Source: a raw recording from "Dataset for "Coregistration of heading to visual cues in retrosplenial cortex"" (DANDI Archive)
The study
The authors image calcium activity in posterior dysgranular retrosplenial cortex of awake, head-fixed mice inside a round, air-floated chamber with visual cues on its wall, to ask how this cortex aligns the sense of heading with visual landmarks.

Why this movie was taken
It is one of many recordings under different cue layouts and ways of changing heading, not chosen for its content. Male mouse SKKS080 (Emx1-Cre; GCaMP6s in excitatory neurons, brighter when calcium rises with firing) is seen by two-photon imaging while a motor turns wall and floor around it. The wall pattern (stars and bars) repeats every 180 degrees. This is the first rotation block, lit according to the protocol. Starting at heading 229 degrees, full turns end at 13.5, 28.6, 43.1 and 57.1 s; cue positions were not recorded. Left: fluorescence, fixed contrast. Right: dF/F against each pixel's 25th percentile in the clip, -17.2% (black) to +114.8% (white), slightly smoothed. 150 frames, 0.4 s apart (four raw frames averaged), 0 to 59.6 s, assuming 10 raw frames/s as in the paper (the file states about 20). Pixels 2.18 µm; central crop, about 785 µm wide. Sideways motion was corrected; focus shifts remain and can change the whole field. Orientation may be rotated or mirrored.

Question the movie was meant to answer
Which neurons, if any, change in calcium as the chamber turns, and does their activity bear any consistent relation to heading or to the repeating wall pattern?

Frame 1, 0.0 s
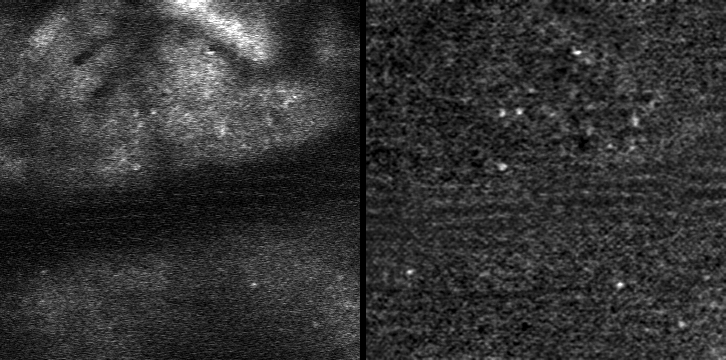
The tissue is posterior dysgranular retrosplenial cortex, which links visual input to the brain's sense of direction. Its excitatory neurons express GCaMP6s: when one fires, calcium enters through voltage-gated channels and the sensor brightens, then fades over a second or more, so a spot marks recent firing, smeared in time. With the head fixed while wall and floor turn, vision and the paws report rotation but the vestibular organs do not. Each turn takes about 14 s, so a cell tied to one heading should light up once per turn, whereas one driven by the repeating wall pattern should do so twice, about 7 s apart.

At heading 229 degrees activity is sparse. Roughly half a dozen compact spots, some 10 to 20 µm across and so about the size of a cell body, stand above their own baselines, including a neighbouring pair, while most of the tissue stays near baseline. Active cells lie on both sides of a broad dark band, probably a large vessel or the midline sinus absorbing light; thin dark streaks are probably smaller vessels. The absence of a field-wide rise argues against a focus shift producing these spots. One frame cannot tell heading tuning from spontaneous firing; recurrence over the turns will be the test.

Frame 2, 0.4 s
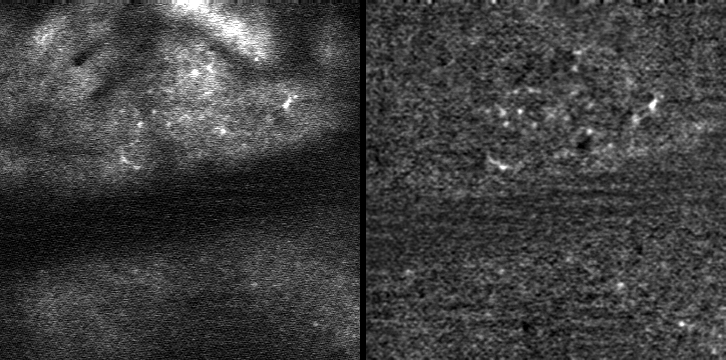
Calcium signal now appears in neuronal processes as well as compact spots. Just above the dark band, the earlier spot has become the bright end of a curved, thin streak roughly 50 µm long, and a second bright, branched element stands out farther along the same side of the band. Their shape suggests dendrites, where calcium can enter during back-propagating spikes or synaptic input. The neighbouring pair remains visible with new spots just beside it, so activity there may be spreading through a local group.

Focus is a serious alternative. Several processes sharpen in the raw fluorescence together, and the whole field brightens by more than 10% within 0.4 s, on both banks, so the tissue may still be settling in depth as the recording starts. The spots across the band dim by half at most over the same interval, which GCaMP6s could manage without any focus change (half-decay roughly 0.4 to 0.65 s in other cortical GCaMP6s mice, PMC4177405).

At the average speed the chamber turns only about 11 degrees in this interval, too little to assign heading or pattern tuning.

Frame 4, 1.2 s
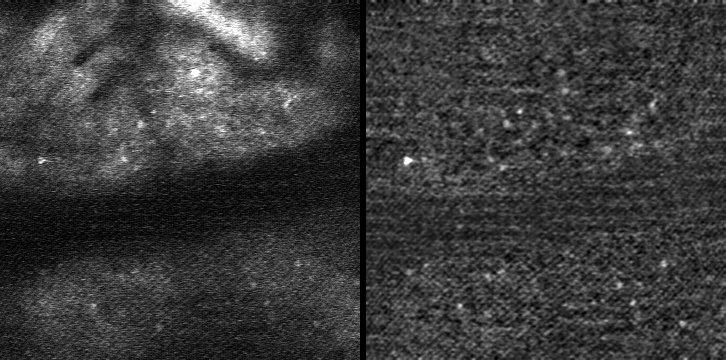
Activity is turning over among a few cells rather than building across the cortex. One new site beside the dark band, well away from the earlier active group, is absent at 0.4 s, appears by 0.8 s and is clearly brighter by 1.2 s. This stepwise rise to a roughly cell-body-sized spot fits calcium accumulating during a short burst of spikes, though a process cut in cross-section could look similar.

Meanwhile the branched element fades in steps but keeps its outline in the raw fluorescence, which suggests calcium being cleared from a process that is still largely in focus. The curved streak loses its bright end mainly after 0.8 s. That is less certain, because fine texture nearby also changes, as it would with a small depth shift.

The neighbouring group has thinned, so my suggestion of local spread is not supported. The chamber has turned only about 32 degrees since the start, so the new site's heading preference, if any, remains untested.

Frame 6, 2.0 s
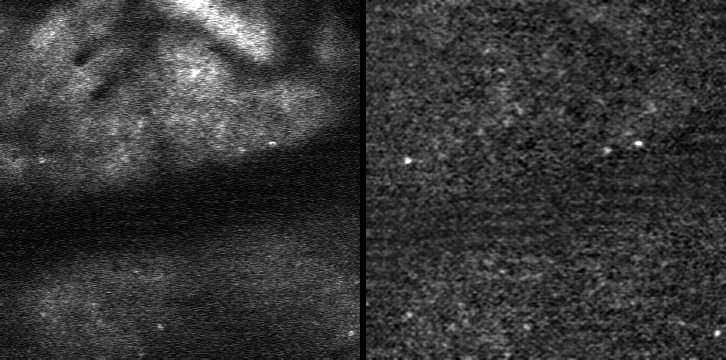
Calcium climbs at one site beside the dark band, probably a cell body or thick process firing repeatedly. It rises in steps from about 20% above baseline at 0.8 s to 45% at 1.2 s and 90% by 2.0 s, when it is among the strongest signals in the field. A second site about 70 µm away on the same bank stays moderately lit from 0.8 to 2.0 s without climbing much, so the two need not share a burst. Both are distinct from the nearby spot that fades as the first one peaks.

The site that lit up around 0.8 s persists but has dimmed, as expected when firing stops and calcium is cleared. Fading elsewhere is harder to credit: between 1.6 and 2.0 s the branched element loses its outline and fine raw texture softens, suggesting a depth shift. The stronger site's rise began before that blur, although refocusing may have added to the final jump.

At average speed, repeats near 9 s would suggest pattern tuning, and near 16 s only, heading tuning.

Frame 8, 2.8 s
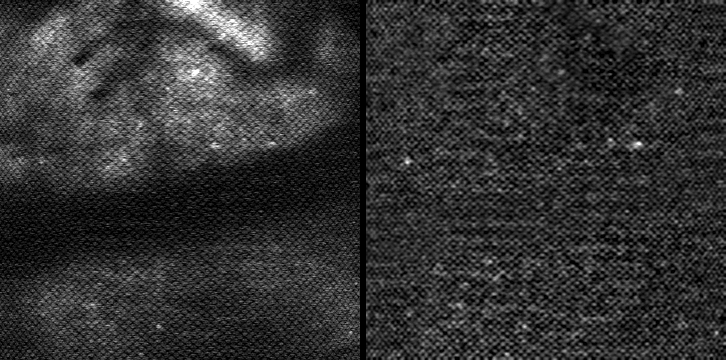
The stronger of the two sites beside the dark band is the best candidate for continuing neuronal activity. It is slightly dimmer than at 2.0 s but stays well above baseline at both 2.4 and 2.8 s, as expected if firing has slowed and GCaMP6s is reporting lingering calcium. Another site about 500 µm away on the same bank also persists and fades.

Its weaker partner falls by more than half by 2.4 s and is almost gone at 2.8 s. That is near the fast end of what GCaMP6s allows, so it may be a calcium event ending or a small depth shift. The small spot near it at 2.8 s lies roughly 20 µm away and is probably a different structure or noise.

Focus probably moved a little: a compact structure on that bank brightens in raw fluorescence by 2.8 s with little dF/F, so it is returning to its usual brightness. Woven electronic noise also grows, hiding weak responses. The chamber has turned only about 70 degrees, so tuning remains untested.

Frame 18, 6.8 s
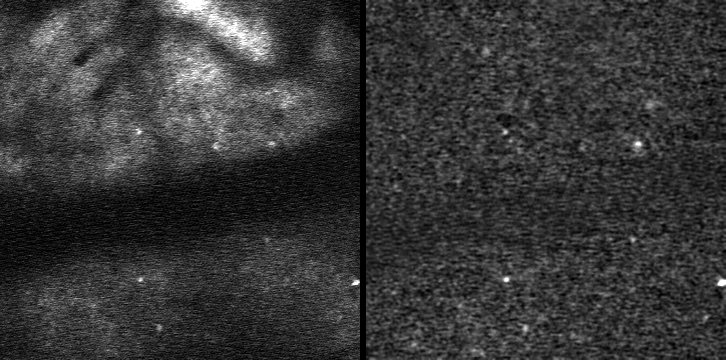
Several sites now show calcium rises on separate schedules, which favours independent firing over one shared focus shift. Beside the dark band, the strong site stays bright throughout. That is nearly 5 s since 2.0 s, longer than GCaMP6s usually takes to fade after a brief burst, so its neuron probably kept firing, and my reading of lingering calcium was premature.

About 125 µm along the same bank, the structure that had only refocused at 2.8 s rises in dF/F by 4.8 s, peaks near 5.6 s and is almost gone by 6.8 s, as in a modest burst. Across the band, one site peaks near 4 s and fades, a second appears by 4.8 s and dims slowly, and a third at the field edge is strong from 6.0 s. A late spot beside a dark patch may be tissue displacement.

This staggering could mean different preferred headings or spontaneous firing. The strong site's activity spans roughly 130 degrees, arguing against a narrow pattern response. Only half a turn has passed, so tuning remains untested.

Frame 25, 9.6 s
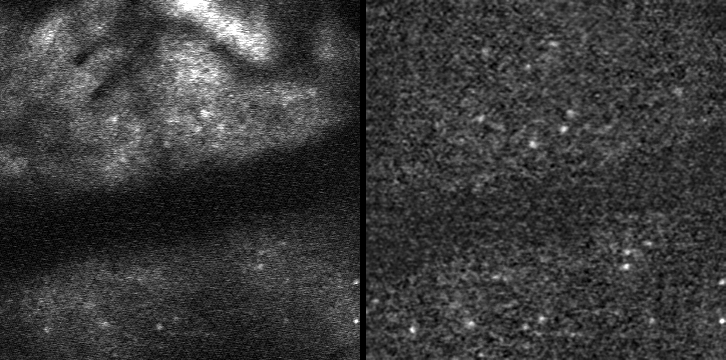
Activity passes to a different set of sites as the strong site beside the dark band shuts off. That site dims in steps from 6.8 s and is weak by 8.4 s, as expected when firing stops and GCaMP6s unbinds calcium. Across the band, the steadily bright site and the one at the field edge fade more slowly, still near half strength at about 9.6 s, so their firing probably tapers rather than stopping at once.

Farther from the band, a new site lights up by 8.0 s, a second about 40 µm away by 8.8 s and a third about 75 µm from the first by 9.2 s. The first two dim by 9.6 s while the third persists. These staggered rises probably reflect separate bursts, though not necessarily in cell bodies. The many spots appearing by 9.6 s are less secure one by one, because the whole field brightens by roughly 5 to 10% on both banks. Fixed texture does not sharpen much beyond that brightening, so a broad rise in activity is at least as likely as a depth shift.

The shut-off site, lit at 2.0 s, does not light again half a turn later, near 8.8 s. That weighs against pattern tuning there, but one missing repeat is weak evidence. A full turn is still needed to test heading.

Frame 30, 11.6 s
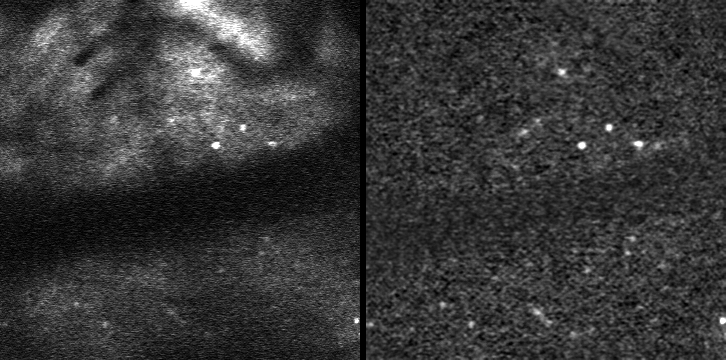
Three sites on the strong site's bank now carry the clearest calcium signals, and two of them have fired before. A pair about 70 µm apart rises almost together by 10.0 s, is near the dF/F display ceiling by 10.8 s and stays bright to 11.6 s. One of the two lies where the modest burst peaked near 5.6 s. This fits two neurons firing repeatedly at overlapping times, probably from shared input or by coincidence.

The strong site of 2 to 7 s relights abruptly between 11.2 and 11.6 s, now looking elongated, so the same neuron or thick process is probably active again. Its two onsets lie about 90 degrees apart in heading, fitting neither a half nor a full turn. Another site farther from the band strengthens over the same 0.4 s.

Of the spots scattered across both banks at 9.6 s, some decay over 1 to 2 s and others are still lit, as calcium events would be. One at the field edge is very bright; it lies about 85 µm from the edge site that fired at 6 s, so it is a different structure.

If the pair follows the wall pattern it should return near 17.6 s; if it follows heading alone, only near 25 s.

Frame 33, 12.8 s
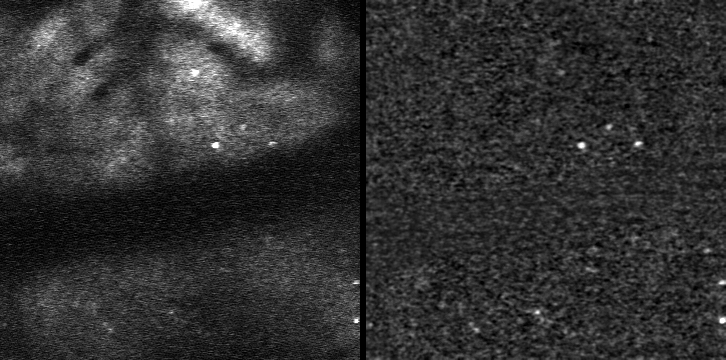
The two neighbouring sites beside the dark band part company, so they probably stop firing at different times. One stays bright through 12.8 s, while its partner about 70 µm away fades in steps from 11.6 s to about half its peak. That weakens, without excluding, the idea that shared input drove both. The lasting signal has now spanned roughly 75 degrees of rotation, though slow GCaMP6s decay broadens it.

The strong site of the first seconds, relit on the same bank, stays near the dF/F ceiling until 12.4 s and then dims, as after a burst of spikes. The site farther from the band decays smoothly over about a second.

Across the band, the edge site that fired at 6.0 s lights again at 12.8 s, while the other edge signal 85 µm away remains bright. Its onset headings are near 29 and 211 degrees, almost exactly half a turn apart. A cell tied to one heading would not do this, whereas one driven by the repeating pattern would. It is only a single repeat, just beginning.

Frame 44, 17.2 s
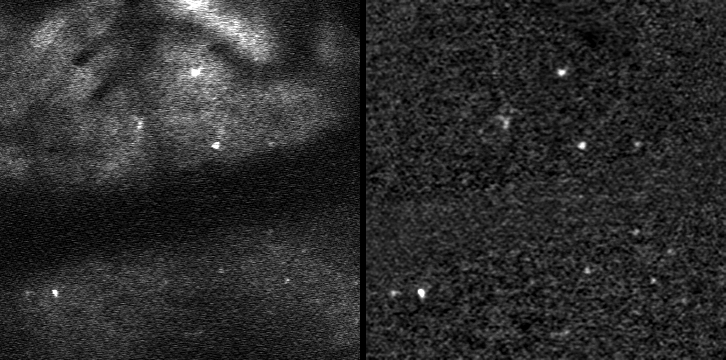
A neuron or process at the field edge fires again for about 3 s, half a turn after its first burst. It is brightest from 13.2 to 15.6 s and fades by 17.2 s, and an adjoining spot about 15 µm away, scarcely lit during the first burst, lights with it. The repeat fits the wall pattern; it should return near 20 s.

Beside the dark band, activity nearly stops, then restarts. The long-lasting site falls to about a third of its peak by 13.6 s and is bright again by 16.4 s, roughly half a turn after its rise near 10 s, though 20 to 35 degrees early. Its 5.6 s burst does not fit that rule. Its former partner stays dark at 17.2 s.

The losses near 13 s follow a decay of about a second, as GCaMP6s allows, so focus need not explain them. A branched process, probably dendritic, and a strong site across the band also appear between 15.6 and 16.4 s. The site farther from the band brightens at 17.2 s, in the same place as at 11.6 s.

From 14.4 to 15.6 s the strong site of the first seconds stays dark at matching headings, evidence against heading tuning there.

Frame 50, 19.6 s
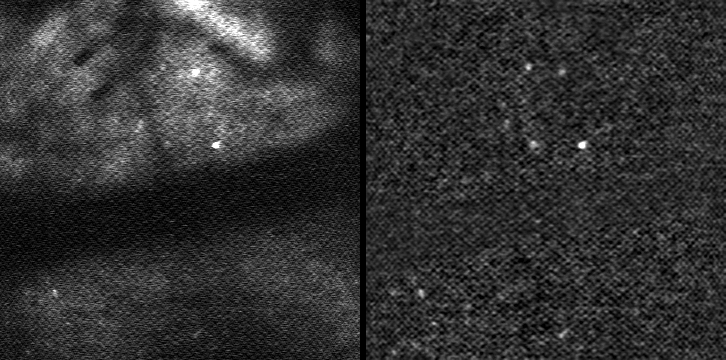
The neuron or process that restarted beside the dark band appears to fire in separate bursts. Its calcium signal decays from 17.2 s almost to baseline by 18.8 s, at a pace GCaMP6s allows, then jumps back by 19.2 s and strengthens by 19.6 s. The signal farther from the band also falls, but its source stays visible in raw fluorescence, so the plane was not wholly lost.

Two new sites light up with that second burst, one about 105 µm along the same bank and one deeper in it. Near-synchronous onset could mean shared input. Focus is less likely, because signals already present do not jump with them. Across the band, the strong site fades gradually.

Two onsets roughly 65 degrees apart weaken the simple pattern response I suggested, and I see no return of the former partner around the predicted 17.6 s. Both onsets fall at headings where this bank was active in the first turn, so broad heading tuning and spontaneous bursting both remain possible.

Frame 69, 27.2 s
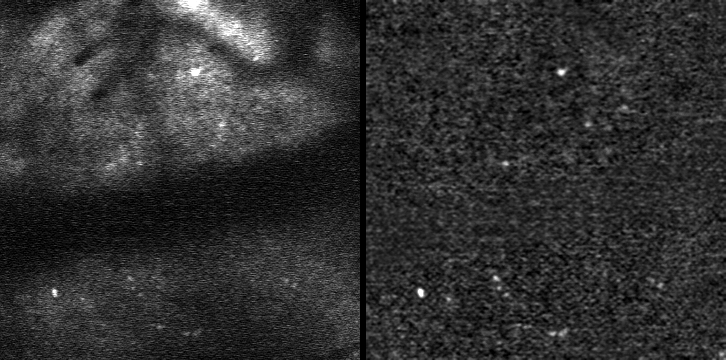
Activity passes from the neuron or process beside the dark band to a site farther from it. The first stays bright through 22.0 s and is faint by 23.2 s. Of the two sites that joined its burst, the deeper one is gone by 20.4 s, but the one along the bank stays lit to about 24 s and outlasts it, so shared input at onset remains possible. The first site stays dark at 24.8, 26.0 and 27.2 s, headings where it fired in the first turn, so simple heading tuning now looks unlikely there.

The farther site, undetectable at 20.8 and 22.0 s, is strong from 23.2 to 27.2 s, dipping at 24.8 s, which suggests repeated firing. Its earlier activity near 11.6 s falls within this heading range; the 17.2 s event does not.

Across the band, the edge site lights by 20.4 s and lasts to about 24 s. Its three onsets, near headings 29, 211 and 28 degrees, are each half a turn apart, so it looks tied to the repeating wall pattern rather than to one heading. Another site on that bank, active after 16.4 s, is very bright again by 25.2 s, fitting neither a half nor a full turn.

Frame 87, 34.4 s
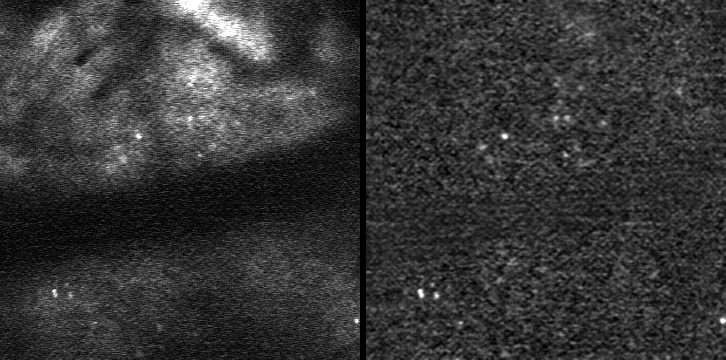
Activity keeps passing between neurons or their processes. Farther from the band, the persistent site decays over about 2 s after 28 s while its source stays visible in raw fluorescence, so firing probably stopped. It shows no return of its 17.2 s event one turn later, near 32 s, though woven noise is strong then. The overlap of its 11.6 and 23 to 28 s activity keeps broad heading tuning possible.

Across the band, the strong site almost shuts off by 30.8 s, then is bright again by 32.0 s, while two others on that bank do the reverse. Opposite changes favour separate firing over one focus shift. Its restart is about one turn after 16.4 s, but the burst that began near 25 s still breaks that rule.

The edge site that followed the wall pattern stays silent at its next expected time, near 27.6 s, and is still dark at 34.4 s, so any pattern response is unreliable. The edge signal at 34.4 s comes from the other edge structure, 85 µm away, last bright from about 10 to 14 s at quite different headings. A new site on the opposite bank lights by 33.2 s and persists. The many faint spots at 34.4 s accompany a small field-wide brightening.

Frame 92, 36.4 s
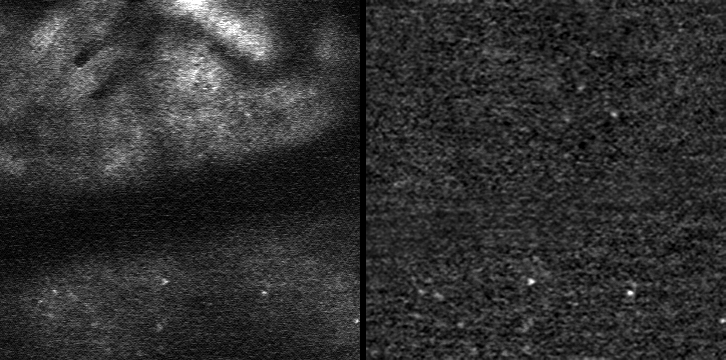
Activity across the band passes from one small set of neurons or processes to another. The strong site and its neighbour about 40 µm away fade together from 34.8 s to less than half their peaks by 36.0 s. A third, roughly 80 µm from the neighbour, peaks near 35 s and is dimming by 36.0 s. A new site then lights at 36.0 s, and another about 215 µm from it at 36.4 s, too recent to trust. These staggered rises, each followed by a fade over a second or so, fit firing passing between cells better than one focus shift.

On the opposite bank, the persistent site decays steadily, from near the dF/F ceiling at 34.0 s to about a fifth above baseline at 36.0 s, as expected when firing stops.

The other edge structure weakens but stays lit to 36.4 s. The edge site that followed the wall pattern, 85 µm from it, shows only a weak rise near 35.6 s, when the matching heading comes round. It has therefore missed two expected bursts in a row, which limits its case to an intermittent response.

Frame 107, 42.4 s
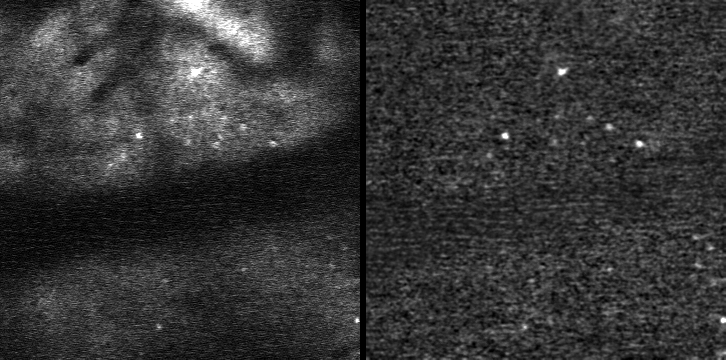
Activity shifts from the bank across the dark band to several neurons or processes on the opposite bank. The two sites that lit at 36.0 and 36.4 s decay slowly, to about half by 38.4 s, so the second was a real event too. On the opposite bank, the site that was bright from 32 to 35 s relights, climbing from 39.2 s to very bright by 41.6 s, as in repeated firing. The strong site of the first seconds beside the band is bright again from 40.0 to 42.4 s, its third active period; its headings do not line up with its first.

The strong site farthest from the band is bright by 42.0 s. At 40.4 s the lit structure is mainly an adjacent one, about 15 µm away. It has now fired late in three turns, near 11.6, 23 to 28 and 42 s, a better heading candidate despite its 17.2 s event. It should return near 55 s; pattern tuning predicts about 49 s too.

The second edge structure stays lit to 42.4 s with one dip, spanning about 200 degrees, so narrow heading tuning is unlikely there. The edge site that had followed the wall pattern shows only a weak rise as the matching heading passes again at 42.4 s.

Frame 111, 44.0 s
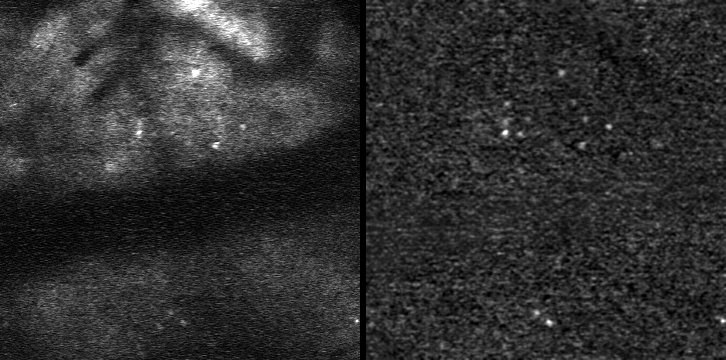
Excitatory activity hands over between neighbouring neurons or processes as the third turn ends and the fourth begins. The heading candidate farthest from the dark band dims after 42.8 s to about half its peak at 44.0 s, with its source still clear in raw fluorescence. Its firing has therefore probably slowed, near the phase where its second-turn activity ended. That modestly supports broad heading tuning; the pattern prediction near 49 s is still ahead.

Closer to the band, the partner of the pair seen near 10.8 s, already lit at 42.4 s, peaks near 43.2 s and fades by 44.0 s, as in a short burst. The strong site of the first seconds fades over the same period, so one focus shift cannot explain both. A third site weakens while a spot about 6 µm away brightens, probably an adjacent process.

Across the band, two sites about 35 µm apart emerge from 42.8 s and stay lit at 44.0 s; both were also active around 11 to 12 s. The second edge structure persists, further weakening narrow heading tuning there.

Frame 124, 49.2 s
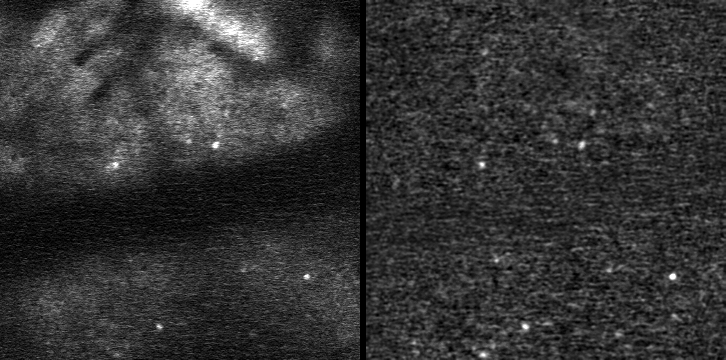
Activity on the bank holding the heading candidate falls nearly silent, then restarts in a different set of neurons or processes. The sites lit at 44.0 to 44.8 s fade to traces by about 46 s, though woven noise could hide weak signals. By 47.6 s two strong sites appear, one next to the dark band with a thin extension, probably a dendrite. By 49.2 s the other has faded by half, while the neuron or process that fired near 10.8 s and in repeated bursts from 16.4 to 22 s is bright again.

The heading candidate shows no pattern return by 49.2 s. Its source grows dimmer in raw fluorescence after 46.4 s, so refocusing could contribute and that absence is weak evidence.

Across the band, the earlier pair fades, a site lit several times before relights at 46.0 s and persists, and another lights by 49.2 s. The second edge structure is lost by 47 s after more than 11 s of activity, covering most of a turn, which rules out narrow heading tuning. The edge site that followed the wall pattern in the first two turns begins only a weak rise at 49.2 s, near heading 25 degrees, one of its matching headings.

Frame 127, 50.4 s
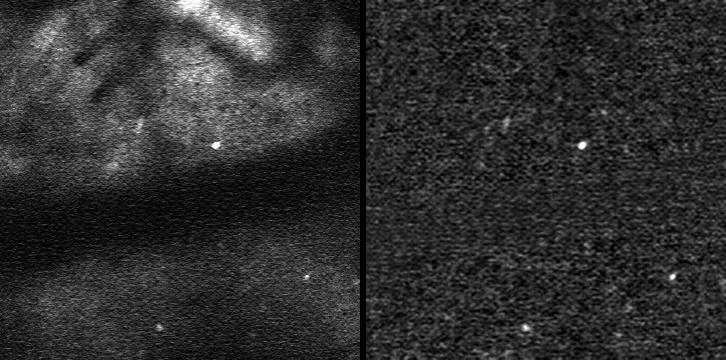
Activity on the heading candidate's bank narrows to one strongly active neuron or process beside the dark band. Its calcium signal climbs stepwise from 49.2 s to 50.0 s and stays near the dF/F ceiling at 50.4 s, as in repeated firing. It is compact, about the size of a cell body, and stands out equally in raw fluorescence. About 220 µm along the same bank, another site fades to a trace over the same 1.2 s, a pace GCaMP6s allows after a burst. These opposite changes favour separate firing, though uneven focus could contribute.

A thin streak, probably a dendrite, emerges by 50.0 s and strengthens slightly; calcium entry or a small depth shift could reveal it. Across the band, two sites stay bright, one dimming slightly after 50.0 s.

The turn is now just past halfway. Matching headings fell near 7, 21 and 36 s. The bright site holds its position across the movie: it was fading at 7 s, bright at 21 s and dark at 36 s, so it does not respond reliably to this heading. The edge site's weak rise peaks at about 40% near 50 s, far below its earlier bursts. The main heading candidate shows no clear signal; its test is near 55 s.

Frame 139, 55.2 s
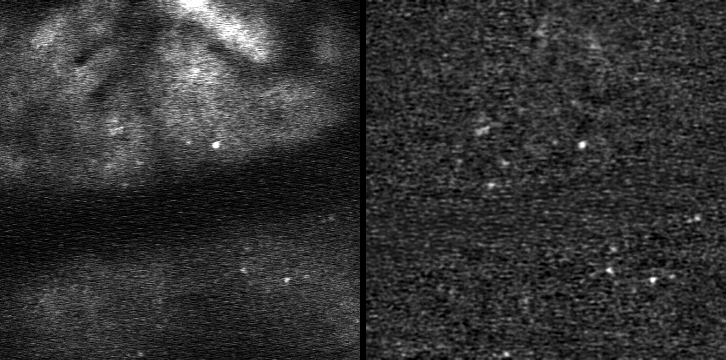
Excitatory activity beside the dark band stops and restarts while another neuron or process fires in between. The strong site fades stepwise from 50.4 s and is lost by 52.8 s, a pace GCaMP6s allows, then is bright again at 55.2 s. The two bright periods lie roughly 130 degrees apart, fitting neither a half nor a full turn, so separate bursts look likelier than simple tuning. About 215 µm away, an elongated site absent at 52.8 s is very bright by 53.6 s and fades by 55.2 s, as after a brief burst.

Across the band, two sites about 45 µm apart light near 53 s, one dipping as the other peaks. Their changes are small and slow enough for GCaMP6s, so two separately firing sites explain them without a depth shift.

The heading candidate's test looks unfavourable: its source is clear in raw fluorescence at 53.6 s, yet dF/F there reaches only about a third above baseline near 54 s and is gone by 55 s, far below its three earlier late-turn bursts. The elongated burst lies about 210 µm away, so it is a different structure and does not rescue the candidate.

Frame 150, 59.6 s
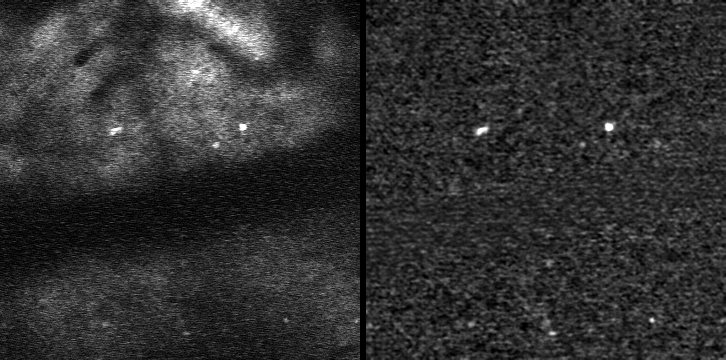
Firing beside the dark band passes from one neuron or process to its neighbour as the fifth turn begins. The strong site stays bright through 56.8 s and is much fainter by 57.6 s, although its source remains visible in raw fluorescence, so firing probably slowed. By 58.8 s a compact site about 70 µm away is strong and stays so to 59.6 s. Both hold the positions of the pair seen near 10.8 s, so they are very probably the same two.

Across the band, the edge site fires strongly again, from 56.4 s, peaking near 57.2 s with the adjoining spot that lit at 13.6 s. Its four bursts began near headings 29, 211, 28 and 215 degrees, always at the same phase of the wall pattern, although on the four passes between 27 and 50 s it stayed dark or rose only weakly. That makes it the best candidate for a pattern response, if an intermittent one.

The elongated site also relights by 58.8 s, about 5 s after its last burst, fitting neither a half nor a full turn. Several other spots across the band fade by 56.0 s, while another strengthens by 56.8 s and persists. The main heading candidate stays unconfirmed in the fourth turn. Over four turns, firing is mostly patchy and staggered.

